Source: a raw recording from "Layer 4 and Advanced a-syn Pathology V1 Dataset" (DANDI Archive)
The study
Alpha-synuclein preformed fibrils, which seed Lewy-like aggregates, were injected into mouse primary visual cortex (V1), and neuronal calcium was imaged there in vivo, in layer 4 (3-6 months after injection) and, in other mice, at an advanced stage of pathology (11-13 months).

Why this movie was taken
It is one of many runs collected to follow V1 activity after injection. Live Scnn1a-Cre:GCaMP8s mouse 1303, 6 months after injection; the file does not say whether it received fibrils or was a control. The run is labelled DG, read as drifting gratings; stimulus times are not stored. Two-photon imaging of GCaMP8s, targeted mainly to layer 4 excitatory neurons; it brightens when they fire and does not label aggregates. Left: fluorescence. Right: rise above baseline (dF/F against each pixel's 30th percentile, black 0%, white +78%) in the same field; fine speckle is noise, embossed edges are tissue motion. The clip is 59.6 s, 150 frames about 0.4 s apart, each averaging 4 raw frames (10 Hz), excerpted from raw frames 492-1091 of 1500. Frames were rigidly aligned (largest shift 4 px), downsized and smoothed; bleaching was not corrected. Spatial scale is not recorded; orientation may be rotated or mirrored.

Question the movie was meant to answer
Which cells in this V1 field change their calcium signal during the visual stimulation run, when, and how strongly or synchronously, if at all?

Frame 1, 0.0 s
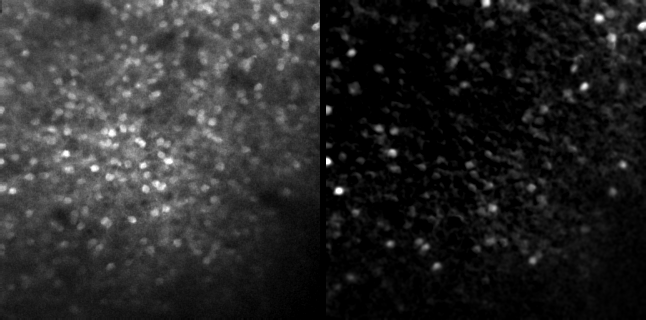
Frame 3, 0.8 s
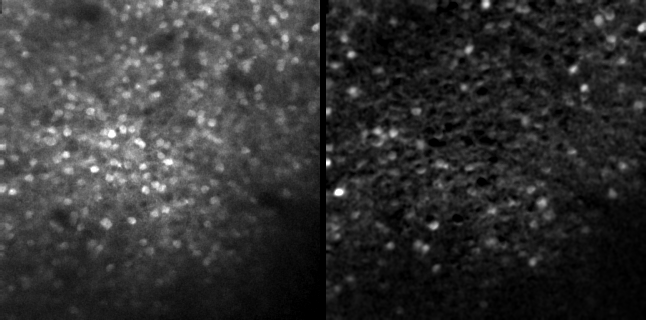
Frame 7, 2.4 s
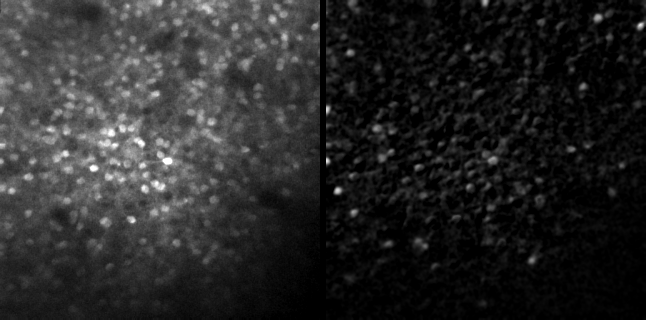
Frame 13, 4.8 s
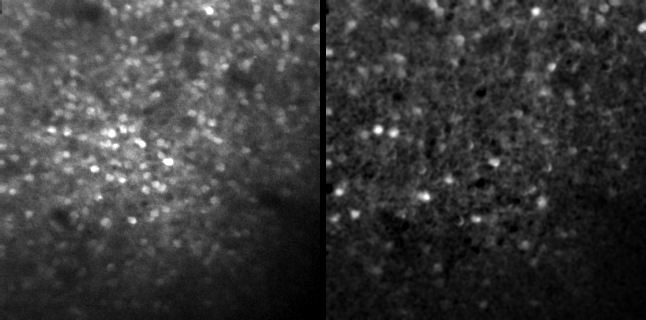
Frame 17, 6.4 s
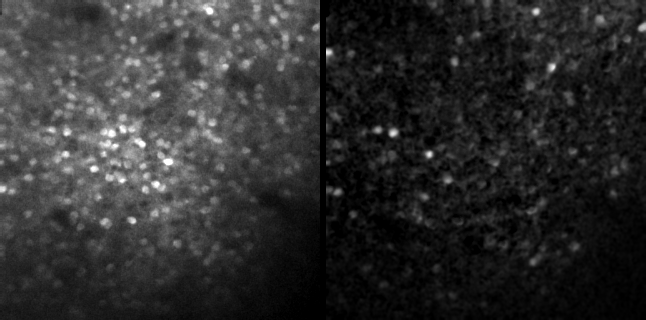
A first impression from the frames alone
Much of the opening active set appears to return about 24 s later. Seen in frames: comparing 0.0-2.4 s with 24.4-25.2 s by eye, several raised somata fall at matching positions. They include a left-edge cell, an upper-right cell, a cell near the upper-right corner, one low below the cluster and one to its lower right. The notes treat the two episodes as separate groups. Established: V1 ensembles can reappear when a preferred stimulus returns and also spontaneously. Inference: a repeated grating, a recurrent ensemble or a shared arousal state could reinstate the set. The match is partial, since other upper neurons join only at 24 s, and I see no clear third return near 49 s, so a fixed cycle is not shown.

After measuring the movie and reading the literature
Some opening cells return, from 19 to 26 s
About 9 of 29 strongly bright brain cells from the start of the movie are bright again about 24 seconds later, more than their own activity levels predict, but a broader, weaker set matches better at about 20 seconds, and the recording cannot say whether a stimulus, the animal's state or the network brought them back.

The question is whether neurons bright in the first seconds of this V1 run come back together 24 s later, and why. The stimulus log, running and pupil data that would settle the cause are not available.

I re-registered the frames, took neuropil-subtracted traces from 364 somata and dropped edge and dim cells. A minority of the opening cells does return. With a high threshold, 9 of 29 opening cells are raised together in a window near 24 s. This is the best later window in the clip and survives a test over all windows in which each cell keeps its own activity pattern (p=0.008). At a middle threshold it is 14 of 50 (p=0.016); at a low threshold 18 of 66, not significant (p=0.118). The broader sets match better at frames 48-54, about 19-21 s. So the opening set partly reappears over roughly 19-26 s, and 'much of the set at 24 s' overstates it.

Other measurements weaken it further. With linear trends removed, the 24 s match is ordinary (79th percentile), and opening cells fall faster than others over the clip (-0.20 against -0.04 dF/F per min), so part of the shared identity is a high starting level in an excerpt that begins mid-activity. The bright left-edge cell falls from 0.88 to 0.18 and several low cells were already raised before frame 60. No 24 s return appears in 4 of 4 other testable movies. Other distant matches are common: a third of reference windows here have one, and 60% in the same mouse's spontaneous run.

On cause, the pixels give limited help. Population rises show a 4 s rhythm in 4 of 4 other grating runs (p<0.05) and not in the spontaneous run (p=0.42); in this movie it is borderline (p=0.058) and its strongest period is 2.6 s. I infer trials of 4 s. A fixed order of eight gratings would make patterns repeat at 32 s; this is the top local lag in only 2 of 5 grating runs, depends on the analysis, and the opening set itself does not return then. If it holds, 24 s would be a different grating, but that is not shown. Arousal remains possible, since mean brightness jumps at frame 60. Focus change cannot be tested in one plane.

The most likely account, about 60%, is ordinary overlap of cells active in several events plus slow decline; a recurrent ensemble is not excluded. Partial reappearance of V1 sets at rest and under gratings is established (PMC8376248), and ordered gratings are routine (PMC8397766). Fibril status is unknown, so nothing follows about disease. No source paper was found.

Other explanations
Same grating back at 24 s (about 10%): needs the stimulus log, which is not stored, so the decisive test cannot be run. Lag of six 4 s blocks is not raised (p 0.18). Blocks eight apart (32 s) have the largest local contrast of nine lags in 2 of 5 grating runs (this and rec_16239188), but the opening set does not return at 32 s (z 0.5-1.0), which counts against a clean cycle.

Stimulus-independent recurrent ensemble (about 10%): needs all 1500 frames and repeated returns; not available. The a check excess fits. Against: the first reader saw no clear third return, and no other movie shows a 24 s return (0 of 4).

Arousal or whole-field state (about 15%): needs running or pupil data; not recorded. Mean fluorescence jumps 0.927 to 1.076 between frames 59 and 60. Against a uniform gain: only 8% of other cells rise >0.1, and the overlap test is conditioned on the number of active cells.

Motion or focus (about 5% as sole cause): in-plane residuals are small; quiet ROIs correlate r=0.11 between epochs vs 0.38 for all. Axial movement cannot be tested from one plane. For the 4 s rhythm, the motion trace in this movie also has some 4 s power (share 0.013 vs 0.018 for activity; no p computed).

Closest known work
Nearest: PMC8376248 (opened, passages): layer 2/3 mouse V1 ensembles at rest and under gratings, compared frame by frame by Jaccard similarity. Same: coactive sets that reappear in part. Differs: layer 2/3, healthy mice, minutes to weeks, known stimulus. Left as new: only that it is layer 4 in a fibril study, with injection status unknown; nothing in principle.
PMC8397766 (opened, passages): mouse V1, 12 grating directions in order (2 s on, 4 s gray), stable responses over weeks, across layers. Same: ordered gratings make responses recur at the sequence period. Differs: 12 directions, other timing, no fibrils.
PMC8643497 (opened, passages): striatal fibrils, raised activity and whisking-related correlation in somatosensory layer 2/3. Same: fibril model and calcium imaging. Differs: area, layer, no recurrence test.
PMC11015011 (not opened, abstract only): V1 stimulus ensembles including inactivated cells.

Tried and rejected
- My first reading, that 24 s is in no way special: withdrawn; a check makes it the best window for the strongest cells.
- Baseline-subtracted trial responses: no significant lag 8 in this movie (p 0.07), so the 32 s hint depends on the analysis.
- Block-permutation test: p 0.002 at lag 8 here, but also p 0.004 at lag 4 in the spontaneous run, so too liberal; p values from it are not relied on. Half-sampling in rec_16239160 did not favour lag 8.
- Gaussian detrending of the opening set: r=-0.09 for frames 60-64 (25th percentile); it goes against the return, but distorts the clip's first frames.
- Random-assignment and plain circular-shift nulls: too lenient alone.
- Raw-data handling: averaging 4 frames and rigid alignment could smear but not create matching identities; per-pixel 30th-percentile scaling comes from this clip and I set a per-ROI baseline the same way; the excerpt (600 of 1500 frames) begins mid-activity, so the opening set's onset is unseen and part of its apparent identity may come from a high start. 0.1% of pixels saturate.

